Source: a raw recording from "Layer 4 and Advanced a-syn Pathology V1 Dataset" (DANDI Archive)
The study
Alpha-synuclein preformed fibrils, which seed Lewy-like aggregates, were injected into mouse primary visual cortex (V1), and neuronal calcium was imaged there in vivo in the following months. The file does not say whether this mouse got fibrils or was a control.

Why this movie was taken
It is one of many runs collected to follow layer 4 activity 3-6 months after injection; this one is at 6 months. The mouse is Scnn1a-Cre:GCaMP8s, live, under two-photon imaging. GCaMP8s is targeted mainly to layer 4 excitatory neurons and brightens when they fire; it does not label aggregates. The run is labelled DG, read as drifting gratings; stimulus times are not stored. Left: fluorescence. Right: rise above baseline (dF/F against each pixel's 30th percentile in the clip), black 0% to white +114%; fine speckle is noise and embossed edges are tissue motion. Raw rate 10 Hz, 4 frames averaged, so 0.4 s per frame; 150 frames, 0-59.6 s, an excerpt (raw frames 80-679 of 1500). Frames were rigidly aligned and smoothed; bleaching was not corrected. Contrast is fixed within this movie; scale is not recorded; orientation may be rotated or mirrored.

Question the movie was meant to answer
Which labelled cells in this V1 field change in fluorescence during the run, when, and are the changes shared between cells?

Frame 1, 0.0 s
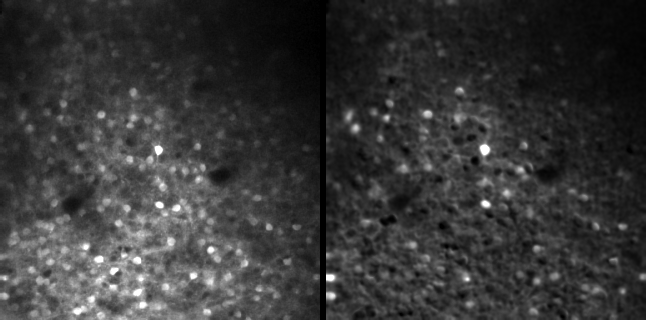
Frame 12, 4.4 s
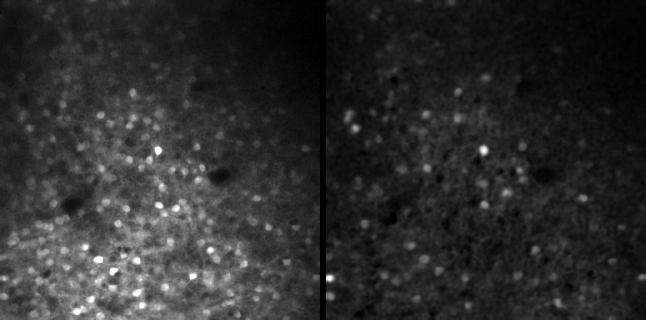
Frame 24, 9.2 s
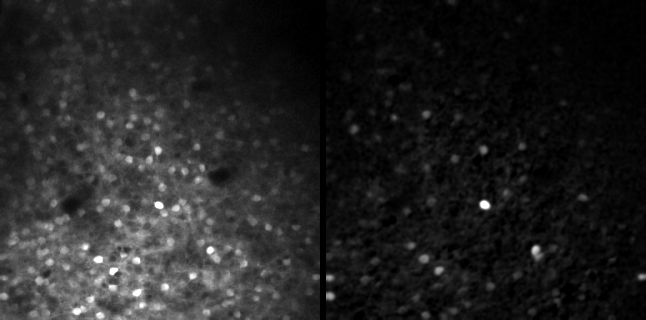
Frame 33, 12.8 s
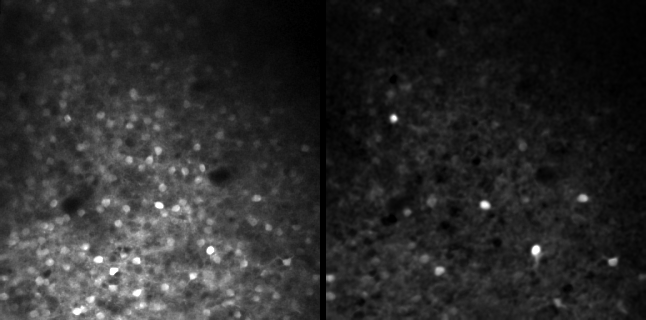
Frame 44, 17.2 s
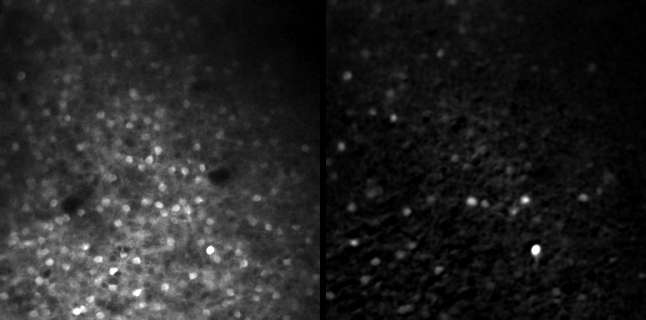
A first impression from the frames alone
Neurons among the least responsive spots in early surges later become the most active. Seen: in the close-ups, the vessel-rim site is one of the darkest spots in the dF/F map at 0.0, 4.8, 8.4 and 12.8 s, while the haze around it is raised. The same position becomes the brightest soma at 38.8-40.8 s. The upper mid-field soma that brightens at 49.2-50.8 s likewise sits on a dark spot at 15.2, 19.2 and 32.0 s. So some dark spots are labelled, responsive neurons and not gaps. Inference: these cells may be held quiet while the network is raised and released when it falls silent. The plain alternative is that a bright, well-expressing soma gains proportionally little from neuropil light and so looks dark whenever the haze rises.

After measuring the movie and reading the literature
One dark spot is a temporarily quiet neuron
One striking dark hole in the activity map is a brightly labelled neuron that was quiet early and fired strongly later, but across the field early darkness did not predict later firing beyond chance, and no cell clearly fell below the level expected of a silent neuron.

Does early dimness predict later firing? In this movie, no. Seven of 28 top late cells were in the darkest early decile (6 of 28 by a related measure), but shifting each cell's own activity randomly in time gives as many. Two other movies of the same mouse show an excess and three from other mice do not on that measure; with many uncorrected tests this is only a lead.

The vessel-rim neuron itself is real. A labelled soma sits at the vessel edge from the first frame, where the dF/F map has a black hole. It is in the lowest 3% of 348 somata at six of seven early times, then has the largest late event, peaking at 40.8 s. The upper mid cell fits less well: dark at 15.2, 19.2 and 32.0 s, ordinary at 4.8 s, and raised 41% near 1 s.

Why dark? Haze adds light to every soma, and dF/F divides it by resting brightness. Of the 28 darkest cells, 27 are brighter than the median. Yet brightness is not enough: none of 36 brightness-matched cells is as dark as the rim cell. It must also have been quiet. Vessel lumens give a leakage factor of 0.24-0.45; at 0.35 a silent rim cell should rise 3%, and it rose 1.5% while its ring rose 21%. No cell of 278 falls clearly below the silent level at factors up to 0.6, and one does at 0.7. Most dark spots are not proven silent: at 0.3, 22 of 28 rise more than a silent cell would.

Was the rim cell held quiet and then released? Cause is untested, and some evidence favours it: its slow course opposes the haze (r=-0.73, when the population median is +0.97), and two of its largest up-steps come when haze is low. But the troughs at 10.0 and 18.4 s do not release it, it ends lower than it began, and only one of five such slow-opposed cells is a top late cell. The upper mid cell follows the slow haze (r=+0.95) and rises mostly at high haze.

The percentile baseline and black clipping deepen the holes; a 60 s excerpt hides earlier and later firing. The record is silent on this and its paper was not found. Neuropil stronger than somata and vessel-based correction are established (PMC5519560). The mouse's treatment is unknown, so no disease reading is possible. I conclude: one cell well seen, sparse firing under haze the likeliest account, no general rule shown.

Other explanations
1. Held quiet by raised network activity, then released. About 10%. For, rim cell only: its corrected trace runs opposite to slow haze over 0-34 s (r=-0.73, against a population median of +0.97; 5 of 278 are below -0.5), it drifts up as the haze falls, its big up-steps at 38.4 and 35.6 s fall at low haze (17th and 29th percentile of the late window), and at factor 0.7 it dips about 0.045 F0 in surges. Against: the 10.0 and 18.4 s troughs do not release it (948 and 979 against 1009 at 0-4 s), it ends lower still (864), other up-steps come at the 40th and 80th percentiles, and only 1 of the 5 slow-opposed cells is in the late top decile. For the upper mid cell the idea fails: slow r=+0.95, and 3 of its 4 largest up-steps come at the 89th-97th haze percentile.
2. Vessel beside the rim cell lowering local haze. About 15% as a contributor. For: its neighbour [220,58] is dark too (D -0.11) and never fires much. Against: many dark spots are away from vessels.
3. Baseline inflated by the late episode. Small for the rim cell (1158 full clip, 1150 early only); larger effects possible elsewhere.
4. Motion or focus. Outlines look fixed but embossing is present; not quantified per cell.
5. Different stimulus preference. Plausible, untestable without stimulus times.

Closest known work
Nearest opened: PMC5519560 (passages). Mouse V1 with gratings; neuropil dF/F generally stronger than somatic dF/F; contamination measured from vessel lumen (typical 0.6) and subtracted. Same: haze above weaker somata, vessel method. Differs: layer 2/3, GCaMP6s/OGB, no link from early dimness to later firing. Left as new: at most one layer 4 cell's time course.
PMC5823956 (opened in passages): FISSA; neuropil contaminates somata and subtraction can give false negative signals. Same hazard.
PMC8643497 (opened in passages): raised activity and synchrony in S1 layer 2/3 after fibrils; not this observation.
PMC7616379 (abstract only): latent silent neurons held by sensory-evoked inhibition in barrel cortex, tested with optogenetics; closest to the suppression idea.
PMC5955878 (abstract only): most V1 cells reduce activity during absence seizures; different state and mouse.

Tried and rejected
My first reading, that brightness explains most of the darkness, was narrowed after a check: brightness-matched cells are rarely as dark. Absolute haze gain does not fall with brightness (rho +0.11); the -0.66 for relative gain is largely built in by the divisor. Median soma haze gain (1.15) is far above the lumen value, so typical somata also fire or sit in brighter local haze. The lumen value itself rises with a looser mask (0.24 to 0.45) and may underestimate contamination in a wide vessel. Early deficit against late activity: rho +0.11, p=0.07; brightness-matched rho +0.20 (p=0.25) and +0.16 (p=0.34): none in the claimed direction. Time-reversed control: 2 of 28. A broken script returned nothing useful. Could processing make it? Dividing by a per-pixel 30th percentile and clipping negatives to black deepens dark spots; 4-frame averaging and smoothing would not create a soma-shaped one. The 60 s excerpt cannot show whether these cells fired before or after. About 1.3% of rim-cell samples saturate.

